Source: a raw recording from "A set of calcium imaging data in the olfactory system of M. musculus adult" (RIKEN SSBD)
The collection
Two-photon GCaMP imaging in living adult mice of olfactory sensory neurons and of mitral/tufted (M/T) cell dendrites in olfactory bulb glomeruli, under controlled nasal airflow and odor presentation. Series vary airflow rate, odor, odor dilution, and periodic versus continuous airflow. Each movie is one trial.

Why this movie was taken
It is trial 4 of field posterior3 in the airflow-rate series, at rate 50 (probably mL/min); no odor is named. M/T dendrites in glomeruli are imaged; GCaMP variant and mouse genotype are not given. Both panels show the same 509 x 509 µm field (1.99 µm per pixel). Left: gray fluorescence, fixed contrast, lightly smoothed. Right: dF/F against the mean of 0-9 s, 4 µm blur: black no change, red +30%, yellow +80%, white +150% or more, blue -25%, cyan -50%. 104 frames, 0.429 s apart, 3-frame running mean, 0.0-44.2 s of 45 s. Airflow times are not recorded; onset near 13 s is only inferred from other sampled trials, and the end is unknown. Sniffs are not resolved, and fast flicker or banding may be aliasing. There is no motion or bleaching correction, so tissue shifts can produce false dF/F changes.

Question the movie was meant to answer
Does M/T dendrite fluorescence in this field change during nasal airflow at this rate and, if so, where, when and in which direction?

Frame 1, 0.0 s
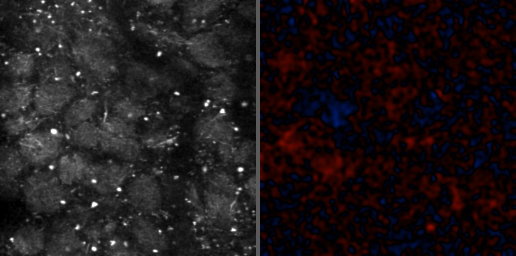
The field is a mosaic of olfactory bulb glomeruli, seen as rounded, faintly fluorescent patches roughly 60-100 µm across. In each one, mitral and tufted cells spread GCaMP-filled apical dendrites, and a few brighter threads are probably dendrite branches crossing the plane. The darker gaps likely hold vessels and unlabelled periglomerular cells. The scattered bright puncta cannot be identified here; they could be processes cut end-on or autofluorescent granules.

From other work, sensory neurons expressing the same odorant receptor converge on a glomerulus and release glutamate onto these tufts, while periglomerular and short-axon cells inhibit them. Many sensory neurons also respond to mechanical pressure, so airflow alone can drive the bulb. This trial asks whether flow raises dendritic calcium through that input, or lowers it through inhibition, and in which glomeruli.

For now the dendrites are in their resting state, before the inferred flow onset. Most glomeruli sit close to their own 9 s mean, but one small neighbouring group is modestly below it while glomeruli beside them are slightly above. Because the differences partly follow glomerular outlines, they may reflect spontaneous, glomerulus-specific activity, perhaps tied to breathing, though noise or slight tissue shift could contribute. Nothing here is yet a response.

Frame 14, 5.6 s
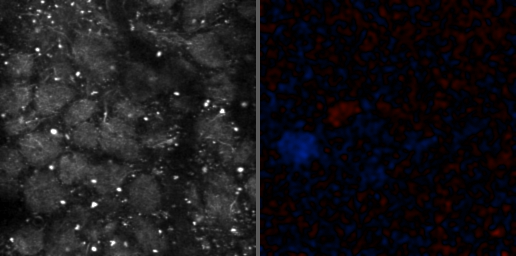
The mitral and tufted tufts are spontaneously active before the inferred airflow onset, and each glomerulus follows its own course. One glomerulus, crossed by bright dendrite threads, starts 6-10% above its mean, dips below it by about 2.6 s, returns near it and is now at its lowest so far, almost 10% down. A small glomerulus beside it goes from about 5% below its mean to 5% above. A third, next to that one, is up at 1.7 s and down at 3.9 s.

These changes are small, within about 10% of the mean, but they fill single glomeruli and run in opposite directions in neighbours, which makes tissue shift or bleaching an unlikely cause. A dip may simply be calcium clearing after earlier activity rather than active inhibition.

In other work, sister cells sharing one glomerulus are synchronised by common sensory input, gap junctions and glutamate spillover, which probably explains why whole tufts change together. Aliased breathing could contribute. Any airflow response must stand out from this background.

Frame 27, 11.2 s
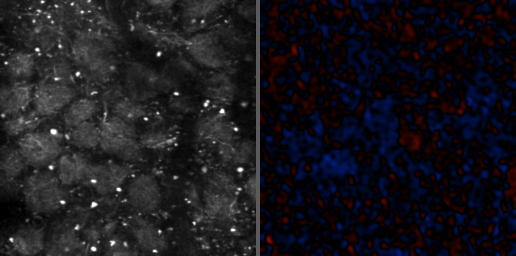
The glomeruli are still firing on their own, and the thread-crossed one shows it best. Its mitral and tufted tufts go from about 10% below their mean at 6.0 s to about 10% above it at 7.3 s across the whole glomerulus, then return close to it by 8.2 s. A rise within little over a second and a similarly quick fall suggest a shared burst of dendritic calcium entry, then clearance. This favours reading its earlier dip as a quiet gap between bursts, since the reference mean includes the bursts, though inhibition is not excluded.

The small neighbour stays slightly raised at 6.4 s, when the adjoining glomerulus also brightens by about 6%, and rises again at 9.4 s. A glomerulus at the upper left dips by about 7% near 8.6 s, one at the upper right rises by about 8% at 9.9-10.3 s, and one below the small pair is low at 11.2 s. The lack of a common rhythm argues against a single breathing-locked drive, although sniffs are not resolved. The finer speckle after 9 s is probably noise or slight drift. No sustained, field-wide response has begun.

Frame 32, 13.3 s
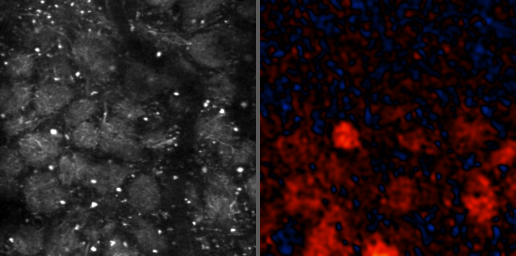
Many glomeruli now fill with dendritic calcium together, the first event that stands clear of the spontaneous background. Until 12.9 s their tufts stay near the mean: the glomerulus that was low at 11.2 s recovers, and the thread-crossed one rises only faintly at 12.0 s. At 13.3 s whole tufts jump within one frame, to roughly 25% in a small round glomerulus and 20-25% in others at the lower and right edges, more weakly elsewhere. The running mean probably blunts this first step and may place it up to a frame early.

The shared timing, near the inferred airflow onset, suggests that sensory neurons across many receptor types have begun driving mitral and tufted cells, probably through pressure on their cilia, though flow-borne odor or a strong sniff is possible. The glomeruli keep their shape and place, so tissue shift is unlikely.

Those in the upper half have not changed, but if lines are scanned from top to bottom, they may simply have been read before the onset, so their silence is not yet evidence of selectivity.

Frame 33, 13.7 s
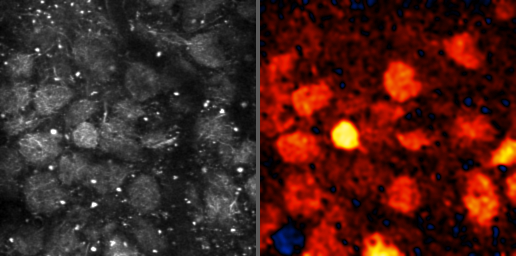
The response now spans the whole field, and mitral and tufted tufts differ in strength and even in direction. Several upper glomeruli that were near baseline at 13.3 s are now roughly 30-40% up, one frame after the lower ones. This supports scan timing as the reason for their apparent silence. The small round glomerulus climbs about fourfold, to roughly 100%, and tufts at the right and lower edges reach about 60%, so calcium is still building, though the running mean stretches the climb.

Selectivity is now visible. A large upper glomerulus and those just below the small round one rise only about 5-15%, while one lower-left glomerulus starts to fall, about 7% across its whole area, as its neighbours rise. Shared sensory drive probably excites most tufts to different degrees, and periglomerular or short-axon cells may suppress that one. Calcium clearing as its resting input stops could also explain the drop. The weak rise between glomeruli is probably out-of-focus dendritic light.

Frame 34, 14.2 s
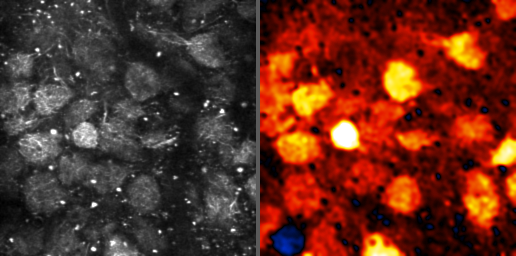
Mitral and tufted tufts keep loading with calcium, and the spread between glomeruli widens. The small round glomerulus goes past 150%, where the dF/F display saturates, but its fluorescence is still readable and puts it near 170%. This step matches the one before it, as averaging over an abrupt rise would give, so its drive need not be strengthening any further. The upper glomeruli roughly double to 65-90%, which fits the same abrupt filling. A weak responder at the lower left gains only a little, to about 30%, and may be levelling off, whereas those at the right still climb to 40-50%.

Dendrite segments between the left glomeruli brighten too, suggesting that calcium rises outside the tufts as well, though out-of-focus light contributes. The glomeruli below the small round one reach about 15-25%, so they respond weakly rather than not at all; the large upper one reaches only 13%.

The lower-left glomerulus sinks further, to about 10% below its mean. In odor responses, falls in mitral and tufted calcium nearly always came with less glutamate (PMC8059884), so withdrawal of its resting input is at least as plausible as suppression by local interneurons.

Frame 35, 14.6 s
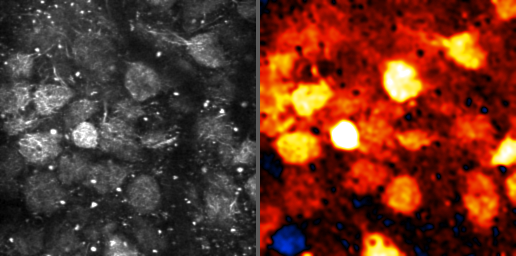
Mitral and tufted tufts now diverge in how long they hold calcium as well as in strength. The small round glomerulus passes 200% by its fluorescence, an upper central glomerulus reaches about 130%, the upper-right one about 80%, and the thread-crossed one, to the left of the small round glomerulus, about 80%. The dendrite-rich glomerulus on the other side of the small one also strengthens, to about 40%. In contrast, weak responders already lose calcium: one at the lower left fades from about 30% to 20%, and a lower-edge one from 25% to 5%.

The running mean could still be completing a sudden rise in the tufts that climb, but it cannot explain why others are falling. Sensory drive probably filled most tufts abruptly and then ended soonest in the weakest, where it may have been only a brief pulse; adaptation, presynaptic inhibition of sensory terminals or local interneurons may have cut it short.

The lower-left glomerulus keeps sinking, to about 14% below its mean, a gradual fall that calcium clearing after lost input would give. Patches of tissue between the lower glomeruli dip slightly below baseline, which could be spreading inhibition, but they are too faint to separate from noise.

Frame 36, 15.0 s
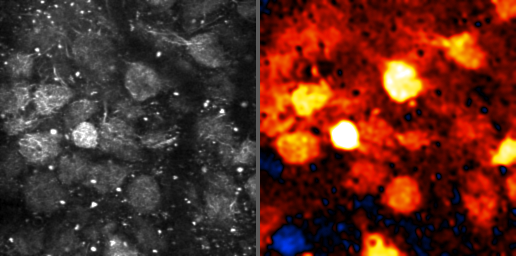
Many mitral and tufted tufts have passed their peak within about two seconds of the onset, while the strongest hold their calcium. The glomerulus to the left of the small round one slips from about 80% to 60%, the upper-right one from just over 80% to roughly 60%, and the lower-right and dendrite-rich glomeruli also weaken. The weak lower-left responder is near 5%. The upper central glomerulus stays close to 130%; the small round one, read from its fluorescence, loses only a few percent of a peak above 200%.

Shared drive has probably eased through receptor adaptation, presynaptic inhibition or a pause between sniffs, while stronger input or slower calcium clearance sustains the largest responses. Bleaching would not spare those.

The suppressed glomerulus is about 15% below its mean. The dips I called too faint to separate from noise now persist and widen, beside the left glomerulus and between the lower ones. They are probably a real decrease, consistent with spreading lateral inhibition, though lost background input, blood-flow absorption or slight focal drift could contribute.

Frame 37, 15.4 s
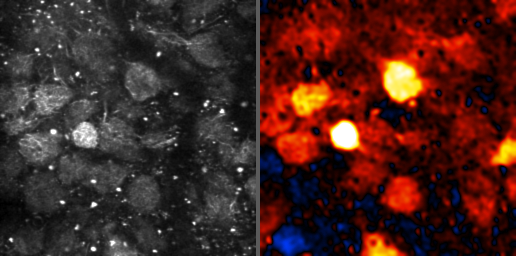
Mitral and tufted tufts are losing calcium at markedly different rates, so the brief field-wide rise is narrowing to a few sustained glomeruli. The upper-right glomerulus falls from about 60% to 25% in one frame, and the one to the left of the small round glomerulus from 60% to roughly 35%. The dendrite-rich glomerulus, though weaker, loses the same fraction as that left one, about two fifths. The upper central one eases by only a tenth, to about 115%, and the small round one still less, to just under 200%.

Calcium clearance at one common rate would cut every response by a similar fraction, so sensory drive probably persists in the strongest tufts while it has largely ended in the others. Different clearance rates or indicator saturation could contribute.

The fall outside the strong responders now reaches a patch just below the upper central glomerulus and more of the lower left, and the suppressed glomerulus stays about 15% below its mean. Lateral inhibition from active glomeruli fits this, but so would fading background input now that the shared rise is over, or slight focal drift.

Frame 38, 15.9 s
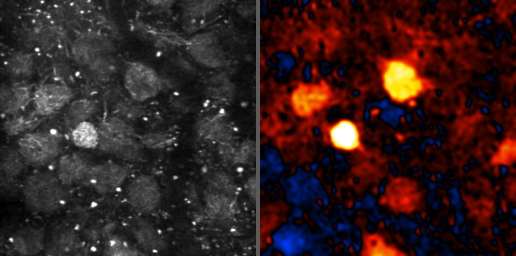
The shared drive keeps fading from most mitral and tufted tufts, while a few retain much of their calcium. The glomerulus to the left of the small round one drops from roughly 35% to 10%, and the right-edge one from about 75% to 40%. The thread-filled glomerulus above that left one loses much less, ending near 50%, and the upper central one eases to about 95%. The small round glomerulus now declines more clearly, from about 195% to 170%, with its lower rim slipping below display saturation. These unequal losses again suggest prolonged input to some tufts, although clearance rates may differ.

The decrease at the lower left now fills most of a rounded glomerulus, about 7% below baseline, so it is less likely to be only noise. This tuft rose to about 30% at the onset, so a pause after excitation would fit, as would interneuron inhibition or loss of its resting input. The dip below the upper central glomerulus also widens, but it lies largely in a dim gap, where blood absorption or reduced dendritic haze are plausible too.

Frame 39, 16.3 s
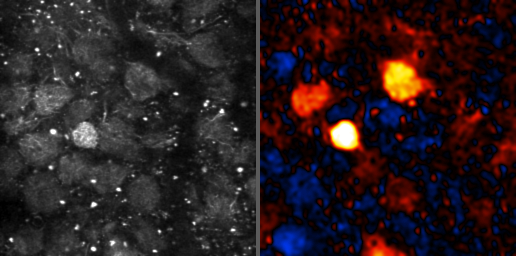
Mitral and tufted tufts are settling into a mixed state, with a few glomeruli still holding calcium while more of their neighbours fall below their resting mean. The right-edge glomerulus drops from about 40% to 15%, and the one to the left of the small round glomerulus is now near baseline. The upper central one slips to about 75%, and the thread-filled one to just under 40%. The small round glomerulus falls to about 150%, dipping under display saturation in parts of its interior.

Two more decreases now follow glomerular outlines: an upper-left glomerulus fills in at about 10% below baseline, and the one wedged between the small round and thread-filled responders goes weakly negative. Both were excited at the onset, to about 60% and 40%, so these are falls after excitation rather than suppression from the start. The second sits where short-range inhibition from active neighbours would act, but the first is farther off. Loss of the spontaneous activity included in the reference mean could explain both, and a faint field-wide loss of dendritic haze may contribute.

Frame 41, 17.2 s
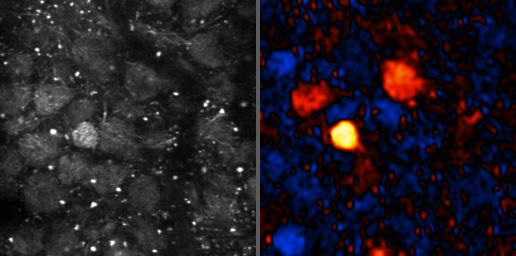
The sustained mitral and tufted responses are now giving way as well. The upper central glomerulus drops from about 75% to 53% and then to 38% in under a second. It was losing only about a tenth of its calcium signal per frame near 15.4 s and now loses more than a quarter, an acceleration that fits delayed withdrawal of sensory drive better than uniformly slow calcium clearance, although indicator saturation could also slow the early fall. The small round glomerulus comes fully below display saturation, to roughly 110%. The thread-filled one ends near 25%, while the weak responders at the right and lower centre return to about baseline.

The large upper glomerulus, which rose less than 20%, now turns weakly negative, and the one wedged between the responders deepens to about -9%. Because these dips grow while their active neighbours fade, lost resting input or long-lasting inhibition is more likely than inhibition tracking neighbouring activity. Slight focal drift could add to the wider decrease. Whether flow has stopped or receptors have adapted is unknown.

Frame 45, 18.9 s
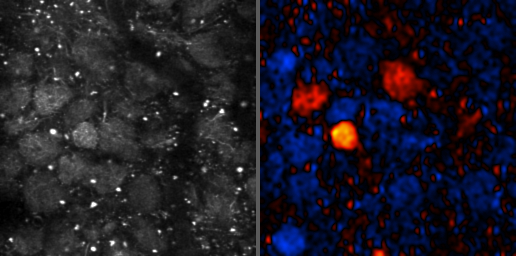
The strongest mitral and tufted tufts keep losing calcium, while the thread-filled glomerulus nearly holds its level. The small round glomerulus falls by half, from about 110% to 55%. The upper central one pauses near 30% from 17.6 to 18.4 s, then steps down to 20%. The thread-filled one stays at 20-25% throughout. It probably still receives weak sensory drive or spontaneous bursts, since clearance at one shared rate would have cut all three similarly; slower local clearance is possible.

The glomerulus to the left of the small round one, excited to about 80% earlier, now sinks to around 10% below its mean, joining the wedged and upper-left glomeruli, which also fell after being excited. The dendrite-rich glomerulus on the other side dips slightly, and some lower and right glomeruli are 5-8% down. After-inhibition or a pause in resting activity fits this pattern. Its breadth means bleaching or slight focal drift could contribute. The lower-left glomerulus, which never rose, stays most depressed, about 17% below its mean, with no sign of recovery.

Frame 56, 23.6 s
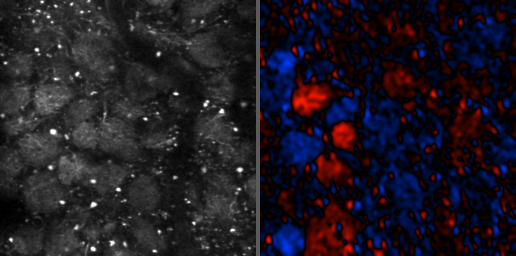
The airflow-evoked response has nearly run down, the wider depression starts to lift, and mitral and tufted tufts are beginning to activate one glomerulus at a time again. The small round glomerulus falls from about 55% to 30% by 19.7 s, then only drifts to about 20%, so a weak drive probably persists. The upper central one fades to roughly 8%. The thread-filled one dips slightly, then regains just over 20%, which favours renewed input or bursting over slow clearance alone.

A lower-edge glomerulus rises gradually from about 22 s, and the one just below the small round one follows by 23.6 s, both reaching about 12-15%. Their staggered onsets resemble the earlier spontaneous activity, although continuing flow could also be driving them.

The faint field-wide decrease is deepest near 21 s and is almost gone by 23.6 s, which argues against bleaching as its main cause. The lower-left glomerulus stays about 15% down some ten seconds after onset, beside the newly active one, and the left neighbour and upper-left glomerulus remain 10-15% down. Lost tonic input or long-lasting inhibition fits this better than a brief inhibitory burst.

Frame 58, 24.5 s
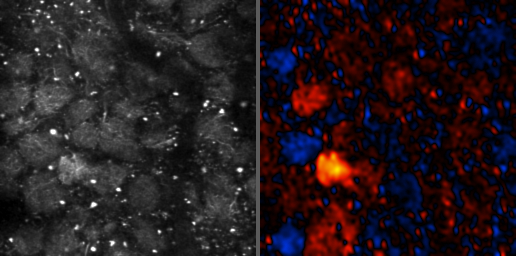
A single glomerulus fires a strong burst while the remaining airflow responses fade and much of the field returns to baseline. In the glomerulus just below the small round one, the mitral and tufted tufts climb from about 15% to 35% and then to nearly 60%, with over 70% in the brightest part, in under a second. The whole tuft brightens within its outline, so its sister dendrites are probably driven together. This glomerulus responded only weakly at onset, so that weakness was not due to poor indicator expression or lack of excitable dendrites. The new burst may be spontaneous or a late, receptor-specific effect of flow or a sniff, but it is not a repeat of the shared response.

The small round glomerulus meanwhile drops below 10%, so the weak drive I inferred there has probably ended; inhibition from its bursting neighbour is possible but not needed. The thread-filled one holds near 20%. Several tufts that sank after the response, including the wedged, large upper and lower-centre ones, rise together toward or just above baseline as the burst builds, so the end of flow or another shared change in drive could underlie both. The left neighbour, the upper-left and the lower-left glomeruli stay 10-13% down.

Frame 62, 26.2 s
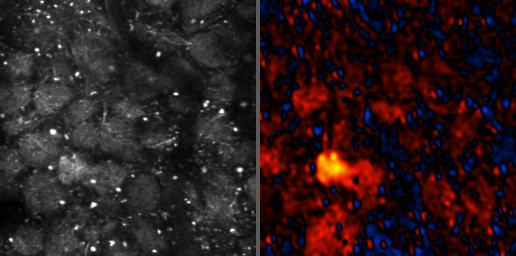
The last depressed glomeruli regain their resting calcium together while the burst next to them persists. The left neighbour, the lower-left glomerulus and the upper-left one climb from 10-13% below their means at 24.5 s to near or just above them by 25.7-26.2 s, after most of the field had already recovered. Their shared timing suggests that mitral and tufted cells regain ordinary input, or are released from long-lasting inhibition; the end of flow could do either, but its time is unknown. Reversal of the lower-left dip, present since onset, argues against bleaching there. The left neighbour recovers beside an undiminished burst, so that burst is not strongly suppressing it.

The bursting tuft holds at about 65%, longer than the early spontaneous burst, so its drive probably continues. The glomerulus to its right climbs from roughly 10% to 20% during this plateau, so scattered light alone cannot explain it; separate input is likely. A left-edge glomerulus reaches about 18% and one below the upper central glomerulus about 14%, so patchy, glomerulus-by-glomerulus activity is returning, while the thread-filled tuft stays near 20%.

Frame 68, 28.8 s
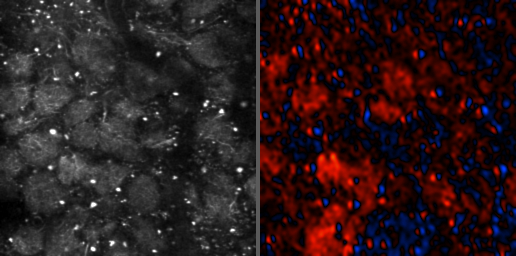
Calcium across many mitral and tufted tufts now overshoots its resting level, while the burst below the small round glomerulus winds down. The field average peaks about 6% above its mean near 27.5 s. Several tufts that had been depressed rise past baseline: the lower-left one reaches about 13% at 27.0 s, the upper-left one 15%, and the one below the upper central glomerulus almost 20% at 27.9 s. Restored or rebounding input would fit.

The burst falls from about 65% to 40% by 27.5 s and just under 30% now. The early spontaneous burst cleared in about a second, so weakening input probably still prolongs this one, although a larger calcium load could also clear more slowly. Its right neighbour eases from 22% to 13%, while the lower-edge tuft holds near 22-25%, so these glomeruli remain independently driven.

The left neighbour's recovery was only temporary: its whole tuft drops again from 27.0 s, reaches about -5% at 27.9 s and is near baseline now. The dip is no larger than this tuft's own fluctuations before the onset, so a pause in its resting input fits, with no need for inhibition from the burst.

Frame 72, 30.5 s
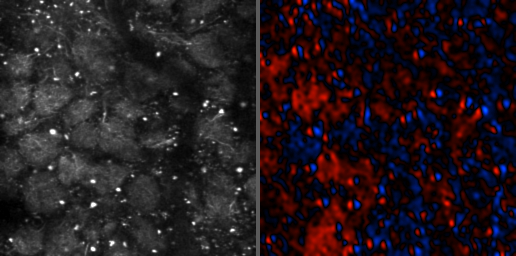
The general overshoot subsides, and the mitral and tufted cells are back to glomerulus-specific fluctuations, with no sign of another shared response. The late burst below the small round glomerulus keeps running down, from about 28% to 14%, and its right neighbour and the upper central glomeruli fade too. The thread-filled tuft strengthens slightly to about 20% by 30.0 s, the lower-edge one eases to 17%, and the upper-left one stays near 13-15%, so some local drive or spontaneous firing probably persists.

The left neighbour is at or just above baseline by 29.2-29.6 s, then its tuft falls again to about -5% at 30.5 s. Two shallow dips roughly 2.5 s apart, the second beside a weakening burst, suggest intermittent input, like this tuft's ups and downs before the onset, rather than a lasting effect of the burst.

The small round glomerulus, the strongest responder, now slips about 3% below its mean, perhaps because its resting activity is reduced. Slight drift, evident in paired opposite signals at puncta, could contribute to this and to the faint wider decrease at the right.

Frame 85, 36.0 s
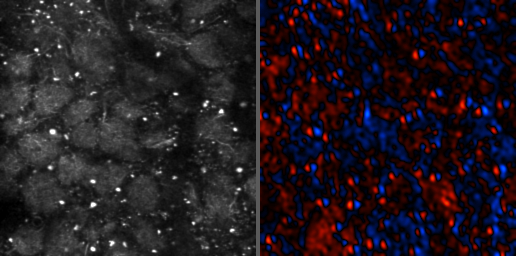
The mitral and tufted cells keep up weak, glomerulus-specific activity as the late burst ends. The bursting tuft below the small round glomerulus and its right neighbour fall from about 10-13% at 31.3 s to 3-5% by 34.3 s, so whatever prolonged them has probably stopped.

The left neighbour's tuft is about 8% low until 31.3 s, slightly above its mean at 31.7-32.6 s, low again by up to 9% at 33.5-34.3 s, then partly recovers. This third dip, about 3 s after the last, makes a lasting effect of the burst still less likely. Intermittent sensory input or recurrent inhibition fits, though three dips do not establish a rhythm, and aliased breathing could imitate one.

Other tufts keep separate timing: an upper-left glomerulus peaks near 20% at 34.3 s, the thread-filled one eases from about 14% to 3-8%, and the lower-edge one from 17% to 12%. The small round and dendrite-rich glomeruli sit a few percent below their means, so reduced resting drive after strong responses is possible, but the differences are small enough for drift, still evident at puncta, to explain them. A lower-right rise of about 10-15% also persists, where drift may contribute.

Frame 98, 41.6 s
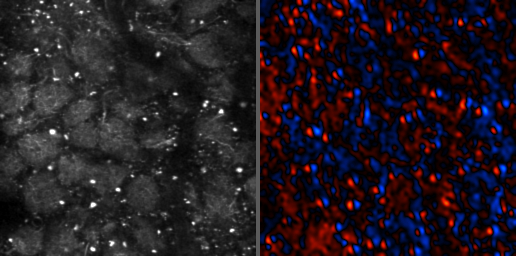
The mitral and tufted cells stay in glomerulus-by-glomerulus activity, with no second shared response. The clearest event is in the glomerulus wedged between the small round and thread-filled ones. Its tuft is about 9% up at 36.9-37.8 s, weakens to 5% at 38.6 s, rises again to about 16% by 40.8 s and fades to 7% at 41.6 s. This glomerulus was depressed after the airflow response, so its dendrites have regained, and now exceed, their resting activity before the onset. The lower-left glomerulus, also depressed then, rises on its own to about 10% near 37.8 s and falls back.

The thread-filled neighbour is raised by about 9% at 38.6 s but near its mean at 39.9 s, the reverse of the wedged one. Both are up at 37.8 s, so separate, intermittent drive fits better than steady mutual inhibition. The lower-edge tuft stays near 12%, probably on weak, persistent input. The left neighbour's dips are now too faint to call.

The lower-right rise falls from about 15% to 6% by 37.8 s and partly returns while the paired signals at puncta persist, so it was probably not drift alone, as I had allowed.

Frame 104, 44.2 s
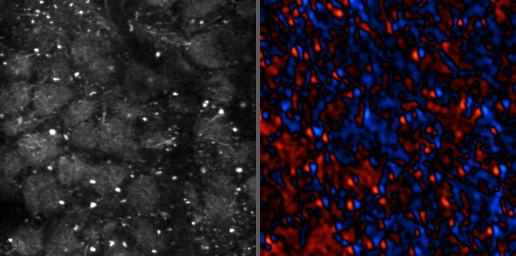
The mitral and tufted cells end the trial still active glomerulus by glomerulus. The left neighbour, which dipped repeatedly after the burst, now brightens across its tuft from near its mean to about 5% above it at 43.8 s and nearly 10% at 44.2 s. Its dendrites can therefore still be excited, so its dips were not lasting silencing; a swing of this size is what it showed before the onset. The tuft to the right of the former burst site rises to about 12% at 44.2 s, with a weaker rise at the burst site. Shared input or a sniff could link these neighbours, but the lower-edge tuft was already near 12%, and no field-wide step accompanies them.

The dendrite-rich glomerulus instead settles about 6% below its mean from 42.5 s, perhaps from reduced resting drive or local inhibition, with slight drift possible.

Overall, the trial shows one strong, shared but uneven calcium rise near the inferred airflow onset, suppression from the start in one glomerulus and after excitation in others, a shared recovery from about 22 s that slightly overshoots, and later local activity. Its timing fits an airflow response, but without flow times this trial cannot prove it or separate pressure from odor.

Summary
Olfactory sensory neurons drive mitral and tufted cell dendrites within receptor-specific glomeruli, and local interneurons shape that drive. Before 13 s, single glomeruli fluctuated independently by up to about 10%, probably from spontaneous or breathing-linked input. Between 13.3 and 14.6 s, most tufts gained calcium together and abruptly, by 10-30% in weak responders and just over 200% in one small round glomerulus, while a lower-left glomerulus sank over about two seconds to 15-20% below its mean. Weak responders faded from 14.6 s and most others by 16.3 s. The upper central glomerulus fell from about 130% to 75% by then, and the small round one declined to under 10% by 24.5 s. Such unequal decay suggests that sensory drive outlasted the shared rise in some tufts. Several excited glomeruli then fell 5-15% below their mean, through after-inhibition or lost resting input. From about 22 s the field recovered, overshooting by about 6% near 27.5 s. Local activity returned too, including one burst to about 65%, and continued to the end without another shared response.

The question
Partly answered. Dendrite fluorescence clearly changes near the inferred onset: the rise begins at 13.3-13.7 s, spans most glomeruli by 14.2 s, and has narrowed to a few by 16.3 s. The direction is mainly up and very uneven, with one glomerulus down from the onset until about 25 s and weaker decreases after excitation elsewhere. The sharp glomerular outlines and opposite signs argue against tissue shift for the main events. Without flow times, the movie cannot show that airflow caused them, how long flow lasted, or whether pressure, odor or a sniff was responsible. One trial at one rate cannot show rate dependence or reliability. The tissue drifts slowly by about 2 µm, so weak late changes, as at 44.2 s, are uncertain.

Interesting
1. The lower-left glomerulus stayed 15-20% down for about ten seconds, outlasting most excitation, without rising first. This could be lasting inhibition or withdrawn tonic input; in odor responses, suppressed mitral and tufted calcium nearly always came with less glutamate (PMC8059884), which favours the second. I am confident of the decrease, not its cause. Imaging sensory terminals there, then blocking GABA receptors locally, would help separate these.

2. The glomerulus below the small round one responded weakly at onset, then burst from 23.6 s, during a field-wide recovery that began near 22 s and reached the last depressed glomeruli by 26.2 s. This could be the end of flow, release from inhibition or coincidence. The burst and the recovery are certain; the link is weak. Repeated trials with recorded flow times and varied durations would test it.

3. Two strong responders held calcium longest, and the upper central one fell slowly at first, then by over a quarter per frame near 17 s. Input may persist longer there, though clearance or indicator saturation could differ. I am moderately confident. Imaging glutamate and calcium together, with a lower-affinity indicator, would test this.

